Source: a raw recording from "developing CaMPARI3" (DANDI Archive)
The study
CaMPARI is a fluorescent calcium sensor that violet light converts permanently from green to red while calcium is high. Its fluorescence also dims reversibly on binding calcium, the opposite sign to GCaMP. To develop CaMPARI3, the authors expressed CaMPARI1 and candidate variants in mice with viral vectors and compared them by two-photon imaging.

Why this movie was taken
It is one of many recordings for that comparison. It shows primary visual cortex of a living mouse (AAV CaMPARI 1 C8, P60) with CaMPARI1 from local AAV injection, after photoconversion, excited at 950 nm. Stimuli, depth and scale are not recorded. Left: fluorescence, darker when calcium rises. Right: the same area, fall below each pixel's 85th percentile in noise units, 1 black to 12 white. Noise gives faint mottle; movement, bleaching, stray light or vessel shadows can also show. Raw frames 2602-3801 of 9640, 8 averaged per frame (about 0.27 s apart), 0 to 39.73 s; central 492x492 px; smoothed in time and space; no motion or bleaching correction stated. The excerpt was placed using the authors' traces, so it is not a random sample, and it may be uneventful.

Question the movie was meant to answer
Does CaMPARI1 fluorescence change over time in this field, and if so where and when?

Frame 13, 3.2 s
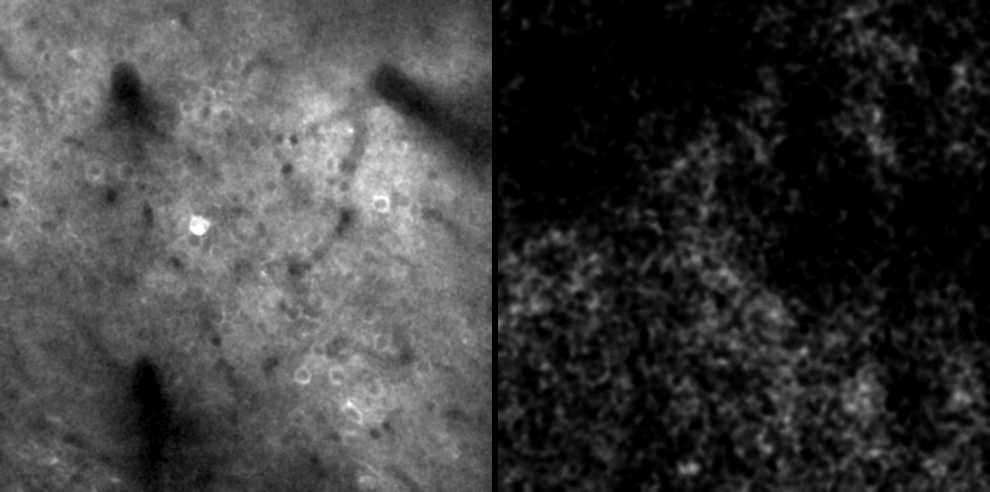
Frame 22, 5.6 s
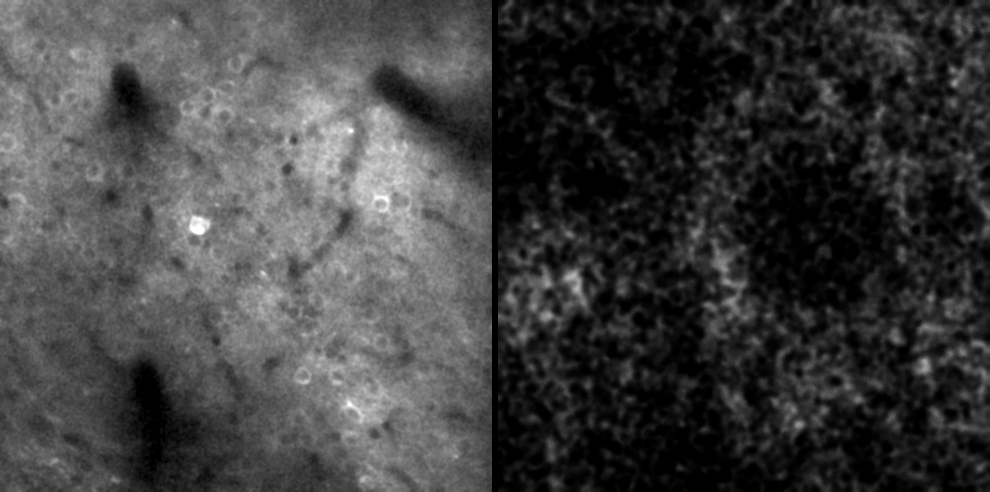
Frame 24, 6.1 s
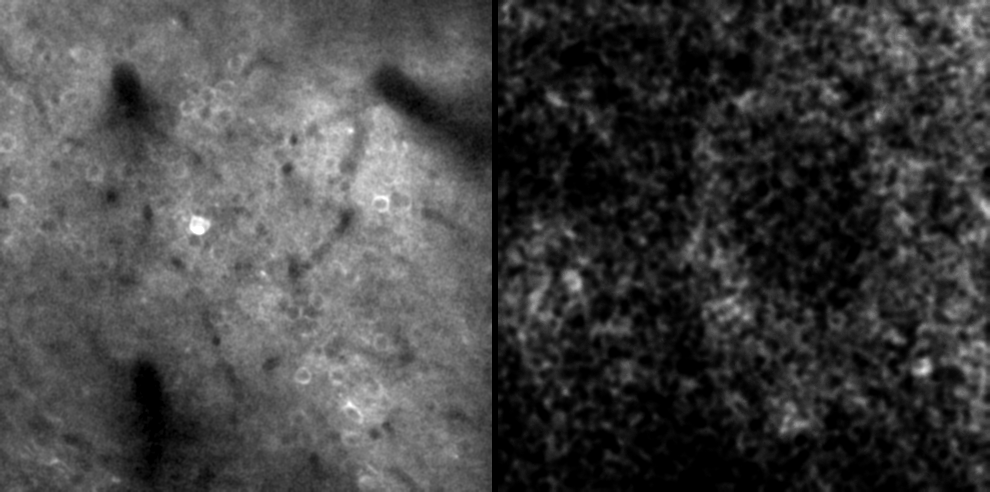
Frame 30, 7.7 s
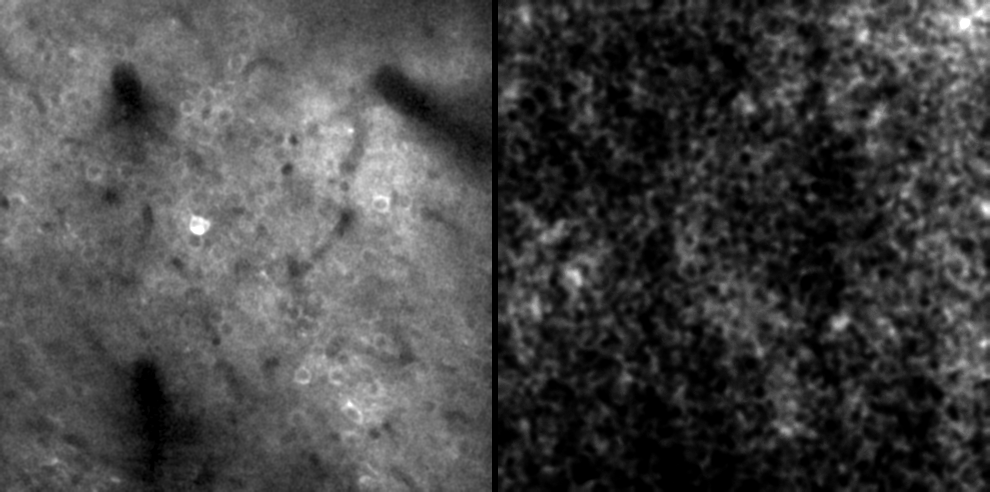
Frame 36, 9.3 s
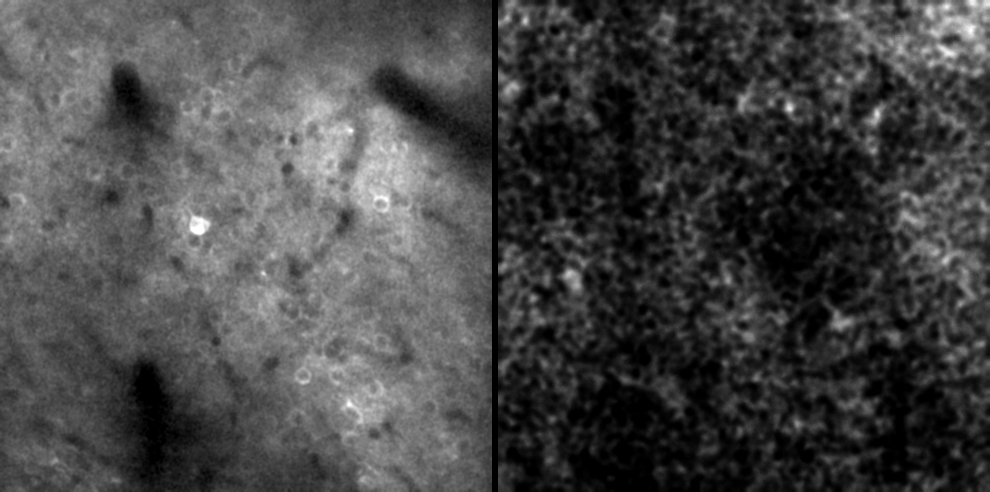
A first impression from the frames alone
A small perivascular place, often a pair of spots, dims repeatedly through the movie. The notes treat the two adjoining patches at 25.9 s as one event. On the contact sheets nearly the same place stands out at 1.1 to 3.2 s (the last local patch as its surroundings clear at 2.1 s), as two small peaks at about 9.1 to 9.9 s and 17.9 to 18.1 s, strongly at 25.9 s, with the lower spot lingering at 27.2 to 28.3 s, and weakly at 29.6 to 30.4 s. The upper member shifts slightly between episodes, so identity is not exact. Possible sources are an active pair of dim cells or dendrites, a perivascular process, or small calibre changes of the adjacent vessel shading labelled tissue. No distinct ring lies beneath it.

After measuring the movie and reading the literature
Paired dimming seen once, not repeatedly
In one recording of a mouse's visual cortex, two small spots near blood vessels clearly dimmed together in only one of six periods where repeats were reported; the other periods were its fading tail, dips at other nearby places, or dimming of the whole field, with one weak possible repeat of one spot.

CaMPARI1 dims when calcium rises. The first reader saw a small place between two vessels dim again and again, often as two spots. First, what could not be tested: there is no depth stack, cell marker or raw file, so the identity of the sources, axial movement, and very weak or brief repeats remain open.

The paired dimming is clear in 1 of 6 listed windows. Near 26 s two compact spots about 33 px apart lost 5 to 6% relative to a local ring, against 0.84% field noise. A stricter surround gives 6.1 and 4.8%. Two stronger sites elsewhere dimmed by 12 and 9% in the same frames. The 27 to 28 s signal is the recovery tail.

Three windows (1 to 3, 9 and 18 s) show no pair at the fixed spots. The deepest nearby points lie 14 to 19 px away and the maps do not match (correlation at most 0.20). At 1 to 3 s the dip is at (145,388), where ring-shaped cells are visible. This place dips again at 12 s when the field is bright.

The 30 s window goes partly against this reading. Its map correlates 0.66 with the event, and the lower spot crosses -2% a second time. Upward crossings are as frequent, so this is not above noise, but a weak repeat of one spot is not excluded.

Five of six windows contain a whole-field brightness trough, more than shifted windows would (p 0.02). The right panel has a fixed baseline, so it brightens at such times. This explains much of the appearance, but not all: the 1 to 3 s window averages only -0.17%. After ring subtraction the area still scores above most random areas (5.4% match it), as several nearby sources would give. The cause of the field-wide dims is untested; coherent neuropil activity and blood shadowing are both known.

Vessel evidence is mixed. The large vessel and one level of the thin one are wider at 26 s, and two right-edge levels shift by 0.7 to 0.9 px, one within its own noise; three levels beside the spots move at most 0.17 px. A vessel cause for the pair is unlikely, not excluded. Sideways motion predicts at most 0.16%.

Single local dips occur in all 5 other movies opened; close synchronous pairs in 2 of 5, with no excess clustering in any. In this movie clustering has p 0.024 from three pairs, a post hoc result. The same spots were found in none.

The closest opened paper, PMC9871923, already reports CaMPARI1 dimming in V1 neurons at 950 nm. What remains is one ordinary event in an excerpt chosen to contain a dip.

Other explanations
1. One recurring pair: needs dips at both fixed spots in several windows. Test run: 1 of 6 clear, plus one marginal at 30 s. About 10%, mostly for a lower-spot repeat at 30 s only.
2. Vessel calibre or shadow: test run and mixed. For: y135 width rises about 10% near 25.6 s, the large vessel is wider at 26 s (45.0) than at 24 s (41.8), the y134 right edge moves 0.71 px and the y118 right edge 0.93 px (inside that edge's 1.47 px noise), y158 left -0.59 px. Integrated vessel darkness also tracked the spots (r -0.44 to -0.68), but that measure follows field brightness. Against: right edges at y126, y142, y150 move no more than 0.17 px; y150 width does not rise; the upper spot does not follow any width outside the event (|r| up to 0.13), while the lower follows y150 with the opposite sign (r 0.59); compact shape. About 10% for the pair. Not excluded for field-wide dims: the large lumen also dims (-3.2% at 9.1 s, -3.6% at 30.4 s).
3. Perivascular glial process: cannot be tested without a cell marker or depth stack. About 5%.
4. Frame shift: xy rejected; axial motion could not be tested.

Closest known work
Nearest: PMC9871923 (opened, passages): CaMPARI1 in mouse V1 at 950 nm, green fluorescence falls in some neurons during gratings; its Figure 4A caption describes example traces. Same sensor, area, wavelength and sign; differs in known stimulus and in analysing cells, not a perivascular pair. Nothing is left as new beyond one unidentified pair in one clip.
PMC5519560 (opened, passages): V1 neuropil noise correlations coherent over at least 200 um; OGB and GCaMP6s, not CaMPARI.
PMC12119086 (opened, passages): haemodynamic occlusion in two-photon imaging correlates with vessel dilation; GFP, usually broad, not compact spots.
PMC6202339 (opened, passages): CaMPARI2 development, background only.
PMC10570384 (opened, passages): activity maps with CaMPARI; only mentions dynamic recording.

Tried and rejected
Sideways motion. Integrated vessel darkness as a width measure: tracks field brightness, replaced by half-height width and edges. The (470,186) row of the crossing test in a check was clipped to y456 and is discarded; the site itself is measured as (470,190). Rise sites as a noise control: beyond 4% there were 11 against 18 dip sites, so dips under about 4-5% are not secure.

Processing: eight-frame averaging, 0.40 s smoothing and 10.8-unit gray steps (about 0.4%) cannot make a 2-3 s, 5% local dip, since it is in the left panel too. They can hide dips of about 2% or brief ones. The right panel's fixed per-pixel percentile and noise scaling can create apparent recurrence during field-wide dimming. The excerpt was chosen for a clear local dip, so event frequency cannot be generalised. The raw 9640 frames were not available.

